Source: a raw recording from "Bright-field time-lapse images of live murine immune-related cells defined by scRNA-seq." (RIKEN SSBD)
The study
Single live mouse cells were filmed in bright field, then isolated with an automated cell picker and profiled by single-cell RNA sequencing, which gave each cell its type. One set covers three cell lines (T cell, leukemia, hematopoietic progenitor); the other covers primary peripheral blood mononuclear cells (CD4+ T, CD8+ T and B cells).

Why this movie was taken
It is one of many single-cell recordings in the blood set, made to pair a live cell's images with its sequenced type; it was not chosen for any event. It shows one primary CD4+ T cell, unlabelled, in greyscale transmitted light (Nikon Ti2-E, 20x objective, one focal plane). Brightness is optical contrast and depends on focus; there is no reporter. 30 frames, 1 min apart, 0 to 29 min. The field is a 32 x 32 µm crop, enlarged 4x from 100 x 100 pixels (0.08 µm per pixel as shown), so fine detail is limited. The crop appears to be re-centred on the cell in each frame (inferred), so travel cannot be read from position. No treatment or control is recorded; medium, temperature and substrate are unknown.

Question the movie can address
What do the cell's shape, outline and internal texture look like over 29 minutes, and do they change?

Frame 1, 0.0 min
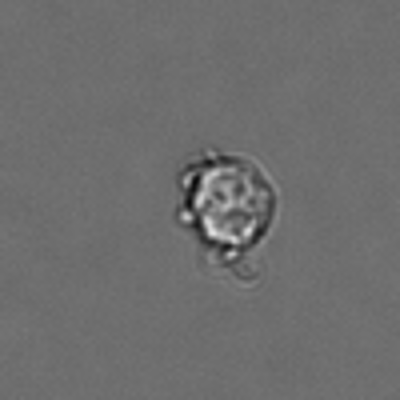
This is a single primary mouse CD4+ T cell, a helper lymphocyte normally circulating in blood. In such cells the nucleus, packed with condensed chromatin, fills most of the volume, leaving a thin rim of cytoplasm. Beneath the membrane, an actin-myosin cortex holds the cell round. Where the cortex weakens or detaches, internal pressure pushes out a bleb; where actin polymerises against the membrane, the cell extends a thin lamella. A migrating T cell polarises, with a leading edge in front and a uropod behind. One-minute sampling can show whether this cell keeps remodelling its surface, but shorter-lived protrusions may be missed.

Now the cell is compact, about 7 to 8 µm across, as expected for a small, probably resting lymphocyte, but its surface is not quiet. Several refractile knobs about 1 µm wide sit along one flank and at the base, and beside the basal knob a faint, rounded lobe reaches roughly 2 to 3 µm outward. Its low contrast suggests a thin, organelle-poor protrusion, either a bleb or a small lamella. The knobs could be blebs, a folded membrane or attached vesicles. The mottled interior probably reflects chromatin clumps and overlying organelles, which bright field cannot separate. One frame cannot distinguish active motility from stress or early apoptosis; whether the protrusions retract will help.

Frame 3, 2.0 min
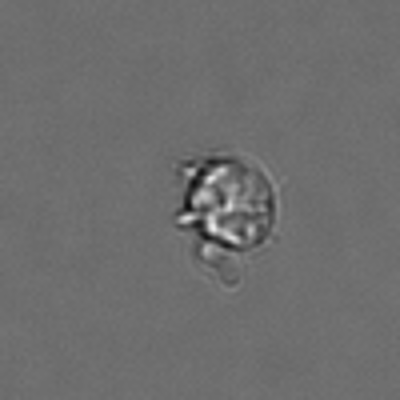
The T cell is actively remodelling its surface while its body keeps roughly the same size, so the cortex is being rebuilt locally without the whole cell changing volume much. The knob beside the basal lobe and the small one at the top are gone by 1 min, and by 2 min the lower flank knob has drawn out into a finger nearly 2 µm long. That stretching favours a membrane protrusion over a stuck vesicle. Against the faint, fixed background texture the body also shifts by more than 0.5 µm away from this flank, while the finger's tip stays close to where the knob's outer edge was. Pulling away from a held tip is therefore a likely driver, though actin polymerisation could add to it.

The pale lobe persists, broadening and then bending into a kinked shape about 3 µm long. In other cells, blebs often retract within 1 to 2 min (PMC4632591), so this continuous reshaping leans toward an actin-supported lamella, though a long-lived bleb remains possible. Protrusions cluster on one flank and the base while the opposite margin stays smooth and advances, so the knobbed flank is trailing, at least for now. The interior pattern also shifts, perhaps because the nucleus and organelles move or the cell rolls.

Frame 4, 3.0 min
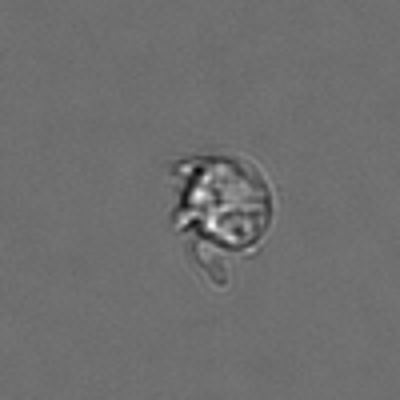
The T cell keeps reshaping protrusions it already has rather than rounding up, so its cortex and membrane are still being reorganised minute by minute. The pale basal lobe has lost its kink and become a smooth, tapering tongue, still roughly 3 to 3.5 µm long. Changing shape at nearly constant reach fits a flexible, thin sheet or tongue, probably with actin inside. A spherical pressure-driven bleb is less likely, though a flaccid, persistent one, or a lamella partly turned edge-on, would look similar.

On the flank, the straight finger has broadened at its base and bent toward the lobe, while the upper knob now looks continuous with the top margin. That continuity further supports cell-borne projections over attached vesicles. A pale crescent along the upper far side is clearer, perhaps cytoplasm between nucleus and membrane or a shallow bulge; focus could contribute. The far margin also moves outward by another 0.4 to 0.5 µm this minute, so a low, broad bulge on the advancing side is plausible. The body's size changes by only a few per cent, with no fragmentation that would point to apoptosis.

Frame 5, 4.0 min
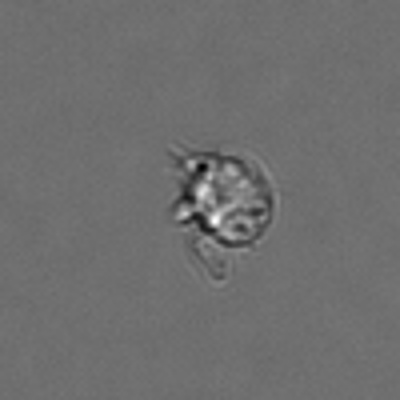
The T cell is now drawing its flank into finer points while the basal tongue holds its reach, so the cortex is being remodelled at separate sites rather than by one whole-cell contraction. At the upper corner of the flank, a faint streak has become a spike about 1 to 1.5 µm long, angled away from the body. A thin, straight process like this is probably an actin-bundled filopodium, a microvillus-like projection or a retraction fibre; a small sheet seen edge-on would look similar. Measured against the fixed background, the far margin has advanced about 1 µm away from this flank since the start. The spike therefore lies on the trailing side, which makes a retraction fibre more likely but does not exclude the others.

The bent finger has widened into a blunt cone, and the straight margin between it and the corner has become uneven, consistent with membrane and cytoplasm being redistributed locally. The tongue remains about 3 to 3.5 µm long but is paler inside, perhaps because it has thinned or tilted. Inside the body, the ring-like feature near the base persists while the band above it tilts, suggesting a slight roll or organelle movement.

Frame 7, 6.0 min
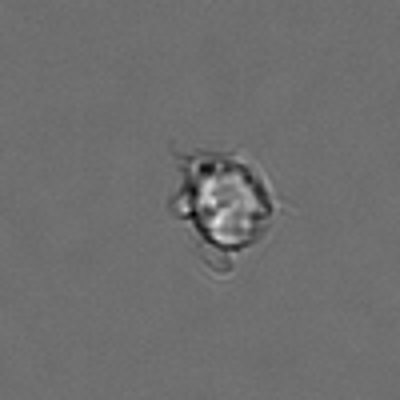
The T cell is now pulling in its basal protrusion while reshaping the far side, which had been smooth, so surface remodelling is no longer confined to one flank and the base. The tongue shortens from over 3 µm to about 2 µm by 5 min, becoming broad and blunt, then narrows to a small rounded lobe by 6 min. Its tip moves inward by more than 1 µm while the basal margin stays in place, so membrane is probably being drawn back as supporting actin disassembles or flows inward, although tilting out of focus could add to the shortening.

Over the same two minutes the body stops advancing, and the far margin flattens, then sharpens into a corner. A very faint thread reaches about 2 µm beyond it, perhaps a filopodium or retraction fibre, and a pale wedge lies below, possibly thin cytoplasm. The loss of a smooth, advancing far margin weakens the earlier hint of polarity. The flank cone shrinks to a knob and the upper spike bends into a hooked thread. The bend does not settle its nature, because bare membrane tethers and thin actin bundles can both bend. The basal ring-like feature is lost by 6 min, consistent with organelle movement, rolling or a focus change.

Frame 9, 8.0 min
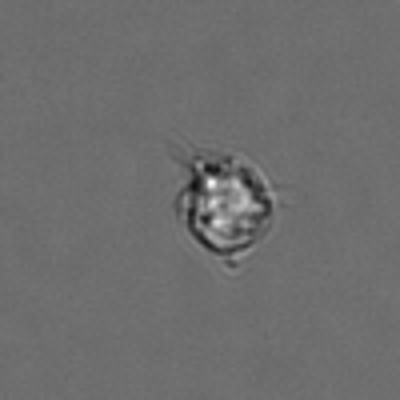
The T cell is taking in its broad protrusions while keeping or extending thin ones. The basal lobe narrows to a wedge by 7 min and to a knob reaching only about 1 µm by 8 min. The body stays in place meanwhile, so this progressive shrinkage supports true retraction, probably by actin disassembly or inward flow, although tilt still cannot be excluded. On the flank, the knob spreads into a shallow, pale crescent against the body, as if its membrane were being folded back or flattened into a low ruffle.

At the upper corner, the hooked thread gives way to straight, paired faint lines about 3 µm long, either two filopodia or retraction fibres, or the edges of one thin process. They leave the body in roughly the place the hooked thread occupied, so this corner keeps bearing thin processes while the base loses its broad one. The far-side thread also swings in angle. A pale band now separates the mottled interior from the basal margin, perhaps cytoplasm exposed as the nucleus shifts or the cell rolls.

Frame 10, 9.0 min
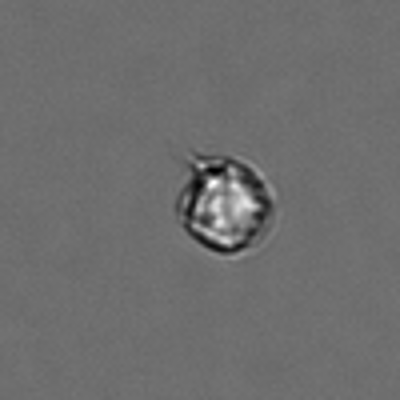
The T cell has withdrawn most of its remaining protrusions and now has a smoother, rounder surface, as if cortical tension is gathering loose membrane back against the body. The basal knob, the remnant of the shrinking tongue, is gone and a continuous margin takes its place, completing a retraction of several minutes. That gradual course fits actin disassembly or inward flow, probably with myosin contraction, better than sudden detachment.

The top margin has also closed into a smooth line, and the far-side thread is no longer visible. At the upper corner, the paired processes are reduced to a short tuft about 1 µm long, with only a faint trace beyond it. The outline is darker and crisper, so a focus change could be hiding the thinnest threads. The flank crescent persists, so the smoothing is incomplete. Body width stays near 7.5 µm, so this is surface withdrawal without obvious shrinkage. The interior pattern rearranges again, leaving rolling or organelle movement unresolved.

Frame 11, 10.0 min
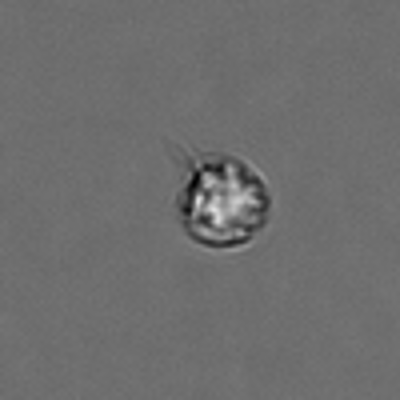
The T cell body is rounding further while its fine processes persist, so cortical tension seems to be smoothing the bulk of the surface without clearing every projection. The angular base has relaxed into an even arc, and the flank crescent has shrunk to a shallow bump under 1 µm high, as if its membrane is being reabsorbed or flattened.

At the upper corner, two faint parallel lines again reach about 3 µm, with the position and direction they had at 8 min. Their apparent shortening at 9 min was therefore probably partly a focus effect, not full withdrawal, though regrowth within a minute is possible. Such stable placement suggests filopodia or retraction fibres, perhaps adhering at their tips, or the edges of one thin sheet.

A pale cap about 1 µm deep now lies along the top margin, perhaps thin cytoplasm or a low bleb. Body width is steady, and the cell shows no fragmentation.

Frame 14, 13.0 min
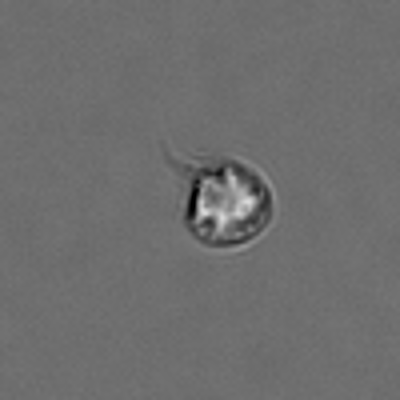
The T cell is drawing its body together and away from the upper corner while a thin process stays behind there, so it looks more polarised than at 10 min. The shallow flank bump is gone by 11 min, leaving a straight, taut-looking flank that moves inward, while the opposite, rounded side advances about 0.5 µm. The projected area falls by about 9% over the three minutes. Cortical tension rounding the cell up into a taller shape could explain this, as could loss of volume.

At the upper corner, the paired lines bend and spread apart by 12 min. By 13 min one is a curved process still reaching about 3 µm, and the other sweeps back into the top margin. That continuity favours a thin, tapering membrane sheet with visible edges over two separate filopodia, and suggests that the pale cap was part of its base, not a bleb. Relative to the fixed background, the body moves about 0.6 µm away while the outer part of the process stays in place within about 0.3 µm. This is how a trailing tail or retraction fibre held to the substrate would behave, and it argues against a leading lamella.

The pale basal band fills with mottled texture, probably as the nucleus or organelles shift or the cell rolls, but the interior as a whole changes less each minute than before.

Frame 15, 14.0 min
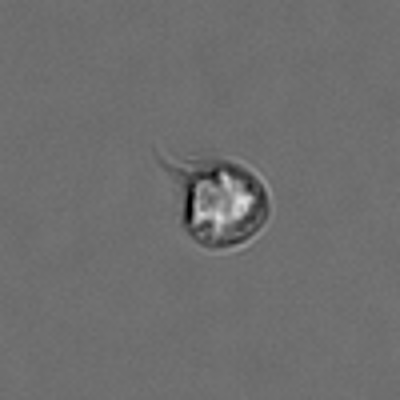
The T cell holds its polarised shape this minute, turning slightly as a unit and not visibly building or withdrawing protrusions. The straight flank, the base of the thin process and the pale cleft in the upper interior all tilt the same way by a few degrees. The interior pattern is otherwise largely retained, including the bright patch toward the rounded side. This shared tilt favours a small turn of the whole cell over independent movement of nucleus and organelles, though it does not explain the larger rearrangements seen earlier.

The curved process keeps its hook and its length, between 3 and 4 µm, and the second line still runs into the top margin. That stability suggests internal support, probably from actin, or tension from an adhesion at the tip. A smoother, clearer edge could reflect tapering or a small focus change. The flank stays straight, so its flattening persists, consistent with sustained cortical tension or side-on contact with something unseen.

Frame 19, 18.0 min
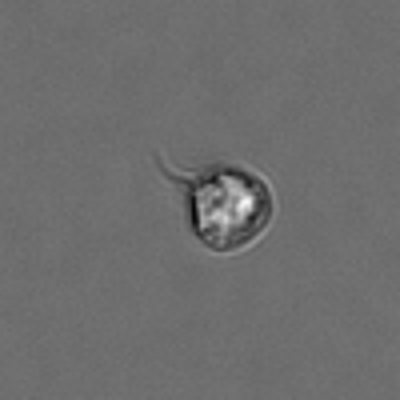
The T cell is holding its polarity, with remodelling now slow and the whole cell turning slightly about a process that stays put. The process keeps its hook and reaches about 4 µm, so it has outlasted the earlier basal tongue. The body creeps another 0.3 µm away from it, while its outer part keeps its place against the fixed background within about 0.3 µm. That fits an adhesion at or near the tip, although no contact can be seen directly and an actin core could support it as well.

The second line, which ran along the top margin, becomes fainter, so that by 18 min the process looks almost like a single curved stalk. Its root may be narrowing or being drawn into the body, but a web of membrane tilted toward edge-on, or a small focus change, would look the same.

The straight flank tilts by about 10 degrees and its dark edge thins, consistent with a slow turn and perhaps slight relaxation. Inside, the upper cleft fills in while the bright patch on the rounded side persists, so nuclear or organelle movement may accompany the turn. Projected size falls by only a few per cent, without widespread blebbing or fragmentation.

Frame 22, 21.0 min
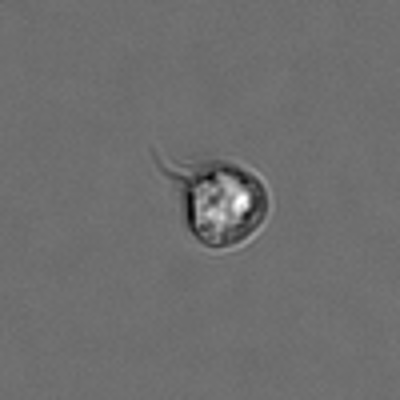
The T cell is in a quiet, stable phase, keeping its polarised shape with little visible protrusion or retraction. The tail-like process has the same hook, still reaches about 4 µm and keeps its place to within about 0.3 µm. The straight flank turns by only 1 to 2 degrees and the body stays within about 0.1 µm of where it was, so both body and process have come to rest. A process that has kept this form since 13 min is probably held by something: an actin core, tension from an anchored tip or adhesion along its length. A relaxed membrane tether with no support would be expected to wave more.

At its root, the faint second line along the top margin is a little clearer by 20 to 21 min. A small tilt or focus change can produce that, and a narrow membrane web at the base remains plausible.

The interior pattern, including the bright patch on the rounded side, is nearly unchanged, so nucleus and organelles show no sign of relocating. An unattached cell would probably turn or jiggle, so this stillness also suggests that the body itself is attached. The near-constant size and lack of blebbing give no sign of the cell breaking up, although they do not prove health.

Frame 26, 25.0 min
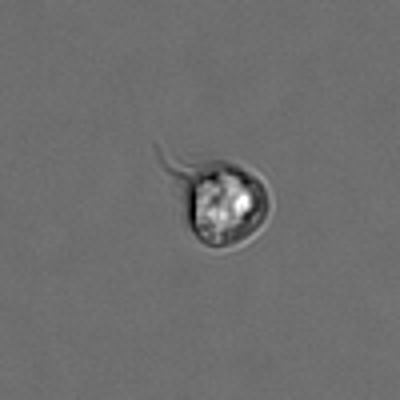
The T cell remains in its quiet state, with no protrusion clearly forming or retracting over these four minutes. The hooked process keeps its reach of about 4 µm, the flank stays straight within about 3 degrees, and the interior pattern, including the bright patch on the rounded side, is nearly unchanged from minute to minute. The second line at the root of the process looks somewhat fainter and more diffuse, which a small tilt or focus change is enough to explain.

The contrast with the first ten minutes suggests that cortical remodelling has slowed, perhaps as the cell settled onto the substrate or as cooling or low energy supply limited actin and myosin activity. Low activity alone would not stop a loose cell from drifting or rolling. Other lymphocytes filmed in this set, including a B cell that hardly travels, keep changing their internal pattern every minute. Attachment is therefore probably part of the explanation here, whatever the state of the cortex. Steady form does not prove static actin, because balanced assembly and disassembly would look identical.

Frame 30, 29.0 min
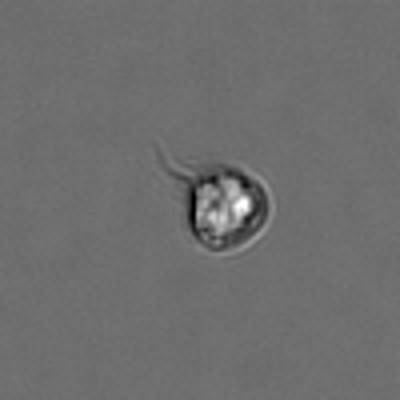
The T cell ends the recording in the same quiet state, with no protrusion clearly forming or retracting. The hooked process still reaches about 4 µm, the flank stays straight, and body size is unchanged within about 1% over these four minutes. The bright patch on the rounded side keeps its place, while slightly sharper clefts and granules elsewhere could come from small organelle shifts or focus. The second line at the root of the process varies in clarity and is visible at 29 min.

Over 29 minutes, the cell went from remodelling several surface sites to holding one polarised shape for about 16 minutes. Its body moved only about 2 µm in all, away from the flank and upper corner, and it had nearly stopped by 17 min. The outer part of the process stayed in place while the body withdrew from it. The process therefore behaves like a trailing tail or retraction fibre held by adhesion, with actin support possible but unseen. So small a shift is not sustained migration.

Cell health cannot be established. There is no late blebbing or fragmentation, but the projected area fell by about 17% from 8 min to the end, mostly by 15 min. That could be a spread cell rounding up and thickening, or a real loss of volume, and persistent shrinkage is an early feature of apoptosis in other cells (PMC3901126).

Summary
A CD4+ T cell's surface shape depends on an actin-myosin cortex that contains internal pressure, local actin assembly that pushes membrane outward, and adhesions that can hold extensions in place. None of these is labelled here, so their roles are inferred.

From 0 to 4 min, this cell remodelled several sites at once and its far margin advanced about 1 µm away from the knobbed flank. Flank knobs became a finger and then a cone, a thin basal tongue changed shape at about 3 µm reach, and a spike appeared at the upper corner. From 5 to 9 min the cell stopped advancing and withdrew the tongue, probably by actin disassembly or inward flow, and by 11 min it had cleared the flank bump. At 10 min the body was rounder, while fine processes about 3 µm long remained at the upper corner. From 10 to 17 min the body drew in and moved roughly 0.8 µm further, leaving behind a single dominant hooked process, which reached about 4 µm by 18 min. The cell then kept this shape, nearly motionless, until 29 min.

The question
The movie answers this partly. Outline and shape clearly change: the cell has several knobs and a lobe at 0 min, a spike, cone and tongue at 4 min, a rounder body with fine processes at 10 min, and a flat-flanked body with a hooked process at 18 and 29 min. Body size is not quite steady. Equivalent diameter falls from about 7.5 µm at 8 min to 7.0 µm at 15 min and 6.8 µm at 29 min, a loss of about 17% in projected area. Other cells in this set show no such fall, even with a focus change. The mottled interior rearranges from minute to minute during the first 10 min, less so to 15 min, and hardly at all after about 18 min, when a bright patch stays near the rounded side.

The meaning of that texture is not resolved, because one focal plane cannot separate nucleus, organelles, rolling and focus. Nor can it say whether the shrinking outline is rounding up or loss of volume. The crop is re-centred, but faint fixed background texture shows a net shift of only about 2 µm, away from the flank and upper corner. The process is therefore on the trailing side of a brief movement, not of sustained migration.

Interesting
1. Surface, interior and position became quiet over a similar period (about 11 to 18 min). Three other CD4+ T cells in this set moved roughly 70 to 90 µm, by migration or drift, and a B cell that stayed in place kept changing its internal pattern. Firm attachment is therefore likely here, perhaps together with lower actin and myosin activity from cooling or stress. The timing is fairly sure, the cause is not. Z-stacks with nuclear and F-actin labels, controlled temperature and a viability dye would separate these.

2. Thin processes recurred at the upper corner from 4 min, and the outer part of the lasting one stayed in place within about 0.3 µm while the body moved about 1 µm away from 10 to 20 min. That favours an anchored retraction fibre or uropod-like tail. Confidence is moderate to high that it is held, and low on which of these it is. Interference reflection microscopy, and ezrin or CD44 staining, would test this.

3. The projected area fell as the protrusions went, then more slowly while the shape was fixed. A cell gathering itself into a taller, rounder form and a cell losing volume would look alike. Confidence is fairly high in the fall and low in its cause. A volume measurement, such as a focal series with a cytoplasmic dye, together with an annexin V or viability stain, would tell them apart.

